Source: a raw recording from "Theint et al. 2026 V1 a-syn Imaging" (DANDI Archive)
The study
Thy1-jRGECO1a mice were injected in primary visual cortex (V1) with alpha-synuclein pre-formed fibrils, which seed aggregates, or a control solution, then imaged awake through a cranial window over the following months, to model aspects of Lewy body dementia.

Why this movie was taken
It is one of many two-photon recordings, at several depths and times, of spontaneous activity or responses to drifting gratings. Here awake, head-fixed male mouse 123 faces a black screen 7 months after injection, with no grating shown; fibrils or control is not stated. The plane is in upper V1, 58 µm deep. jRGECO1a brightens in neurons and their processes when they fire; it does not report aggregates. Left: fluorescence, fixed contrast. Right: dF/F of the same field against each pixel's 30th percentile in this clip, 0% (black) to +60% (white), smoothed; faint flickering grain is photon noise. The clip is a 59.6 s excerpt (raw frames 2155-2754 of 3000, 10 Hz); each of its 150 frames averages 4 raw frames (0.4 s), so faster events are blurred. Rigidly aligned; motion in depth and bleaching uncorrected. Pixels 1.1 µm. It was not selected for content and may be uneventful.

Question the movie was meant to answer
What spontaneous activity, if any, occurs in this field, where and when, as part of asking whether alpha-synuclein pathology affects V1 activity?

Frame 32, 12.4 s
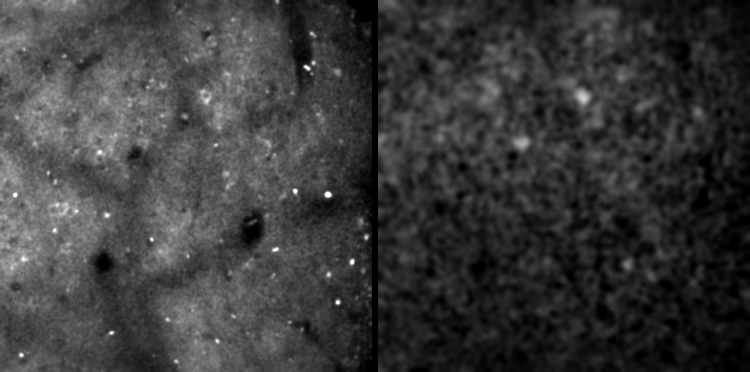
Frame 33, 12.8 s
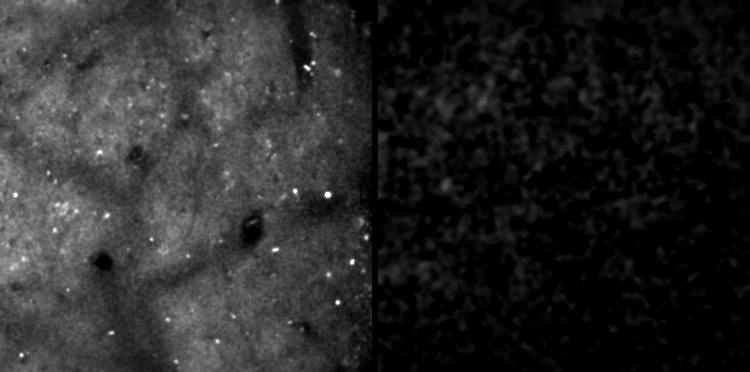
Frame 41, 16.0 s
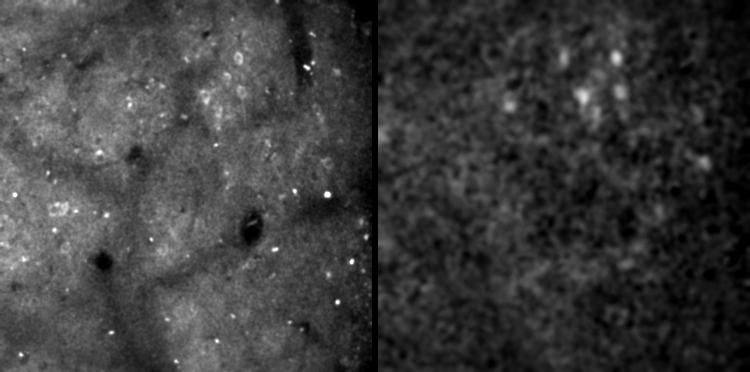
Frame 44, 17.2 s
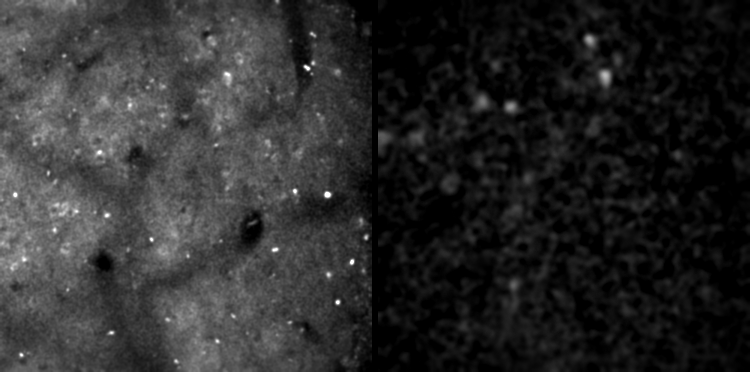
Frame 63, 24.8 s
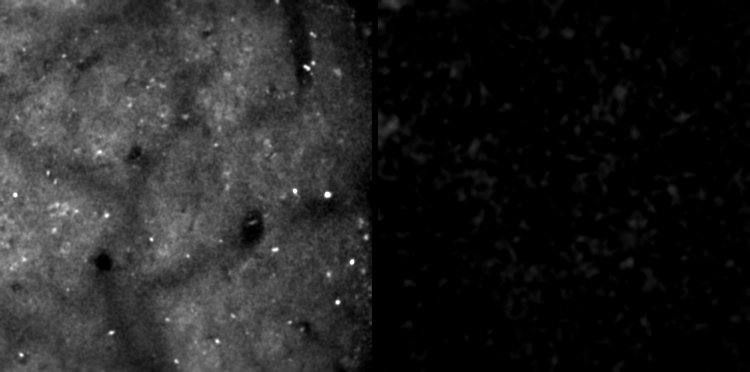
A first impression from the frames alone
A distant cell pair fires together repeatedly, each time when neuropil is dim or recovering from a trough. Seen: the two cells light together at 12.0, 14.4-15.6 and 51.2 s. At 15.2 s they are almost the only bright objects over neuropil that is below baseline. At 50.8 s the whole dF/F field is black except for two faint specks, one at the soma below the vessel and one at the curved process, 0.4 s before the pair appears. Inference: the pair may belong to a small ensemble that is released when shared drive pauses, or that leads its return. Chance coincidence, or a depth shift that dims neuropil while sharpening some cells, is also possible.

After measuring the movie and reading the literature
Two distant neurons repeatedly fire together at rest
In one minute of resting activity, two visual-cortex neurons about 170 µm apart lit up together three times, more than chance predicts; two of the three times came during or just after a brief dip in background fluorescence, too few to show that the dip matters.

The question was whether two neurons in superficial V1, about 170 µm apart, fire together, and whether they do so when the surrounding neuropil is quiet.

They do fire together. Both are ring-shaped somata that brighten visibly in the fluorescence panel. All three episodes of the lower cell (B) coincide with the upper cell (A), which also fires twice alone. Their correlation is 0.75 whichever neuropil subtraction is used. Because the pair was picked by eye, I compared it with all 796 distant ROI pairs: it is the highest, beyond what independently shifted traces give (95% limit 0.59). It remains after removing the average of the other cells. Among five other movies, one has a comparable pair, in mouse 328. 'Together' means within about 0.4 s, the averaging used for the movie.

The link to quiet neuropil is weak. Two of three joint episodes occur during or just after a field-wide dip of about 10%; the event at 12.0 s does not. A begins in or just after a dip in four of five episodes (p=0.013; corrected p=0.007 for the preceding frame), but B in only two of three, with p from 0.03 to 0.22 by threshold. Neither cell is reliably anticorrelated with neuropil at the same moment once subtraction is fitted. None of the five other movies has cells that prefer dips. The isolated look at 15.2 s is exaggerated because the dF/F panel turns black below baseline; a third cell is brighter then, and the curved process reported at 50.8 s is not in that panel.

I first found that many cells begin firing after dips in this field (2.12 versus 0.74 per frame). That did not survive: without duplicate outlines and ROIs tied to the pair it is 0.88 versus 0.60, p=0.23, and no more than in frames of similar brightness.

The dips are probably not a laser or light-leak artefact: static puncta keep their mean brightness and the change scales with tissue brightness. Individual puncta do vary slightly more in dips than in random frames, so some depth motion is possible. That the dips are lulls of neural firing is inference.

The best reading is a small spontaneous ensemble. Such ensembles are known in awake V1 (PMC8376248), as are varied coupling (PMC6557841) and field-wide neuropil coherence (PMC5519560). What remains new is one pair in one minute of one mouse. Release by paused drive, shared input and arousal are all untested; no behaviour trace or full recording was available, the source preprint could not be opened, and nothing here bears on alpha-synuclein.

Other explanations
1. Chance coincidence (about 7%). For: 3 events. Against: checks.
2. Shared arousal or movement drive (about 40%; overlaps the best explanation). No behaviour trace; cannot be tested. Removing the mean of other ROIs leaves r at 0.75, so drive common to most active cells is not enough.
3. Depth motion (about 5%). For: over pooled trough frames individual static puncta deviate more than in random frames (rms 0.072; 97.5% limit 0.055), and their mean |r| with global is 0.092 versus null 0.067, p=0.007. No depth stack. Against: mean punctum brightness is independent of global signal (log slope -0.002) and changes by no more than about 6% across the 10-20% jumps listed; A lights twice without B.
4. Gain flicker or light leak behind the dips (about 3%). Against: unchanged puncta; slope rises from 0.03 in dark to 0.91 in bright tissue. They would not create A-B events anyway.
5. Over-subtraction creates anticorrelation with neuropil: accepted for the simultaneous relation. B's r with global is -0.27 (p=0.014) at full subtraction, -0.08 (p=0.12) fitted, +0.14 raw; A's is -0.13, 0.00 and +0.28.
6. The whole population resumes after dips: rejected. 2.12 onsets per post-dip frame against 0.74, p=0.007 fell to 0.88 against 0.60, p=0.23, and to no excess over frames matched for global brightness (0.69, p=0.34); no threshold gave p<0.18.
7. B leads A. B is nearer its peak at 30, 37-38 and 128; lag correlation is skewed 0.61 versus 0.45. Within one 0.4 s bin; indicator nonlinearity suffices. Cannot tell.

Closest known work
Nearest: PMC8376248 (opened, passages): neurons co-active in ensembles during spontaneous activity in awake mouse V1, pair coactivity tested against circular shifts. Same phenomenon and similar test; there, layer 2/3, many cells, weeks. What is left as new is only a single instance: one pair at 58 µm depth, and A's onsets near neuropil dips (4 of 5).
PMC6557841 (opened, passages): spontaneous pyramidal correlations in awake V1 span weakly to strongly coupled cells. Same: cells differ in coupling; no dip relation in passages read.
PMC5519560 (opened, passages): neuropil noise correlations coherent to at least 200 µm. Matches the uniform dips; gratings, no post-dip firing in passages read.
PMC11015011 (opened, passages): cells inactivated while others are active during stimuli. Stimulus-driven, so only loosely related.
PMC10089924 (abstract only): arousal and cortical synchrony in mouse visual cortex. PMC8643497 (abstract opening only): cortical dysfunction after fibril seeding. Neither shows such a pair in the text returned.

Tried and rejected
- Population rebound after dips: significant at first, lost after removing duplicate ROIs and ROIs tied to A or B, and against brightness-matched frames. Absent in 5 of 5 other movies at the threshold used. In the 200 µm grating movie it reaches p=0.027 at the 15-20% thresholds, but not against matched frames (p>0.35).
- Simultaneous anticorrelation with neuropil: depends on the subtraction.
- Gain flicker, light leak, lateral drift: rejected. Depth motion: unlikely, not excluded.
- Vessel size: dark-lumen area somewhat smaller in the long dip (about 585-620 px at frames 37-41; mean 654, SD 28), weakly related to global (0.32), partly a threshold effect; not pursued.
- Curved process at frame 128: not in the dF/F panel.
- Making of the movie: 0.4 s averaging can merge firing that was sequential at 10 Hz, so 'together' means within about 0.4 s. Resizing and 1-3 px smoothing cannot link cells 155 px apart. The per-pixel 30th-percentile baseline makes the right panel go black in dips, exaggerating the isolation of the two cells; the left panel shows them too. The 600-of-3000-frame excerpt was not chosen for content, but limits the count to three.

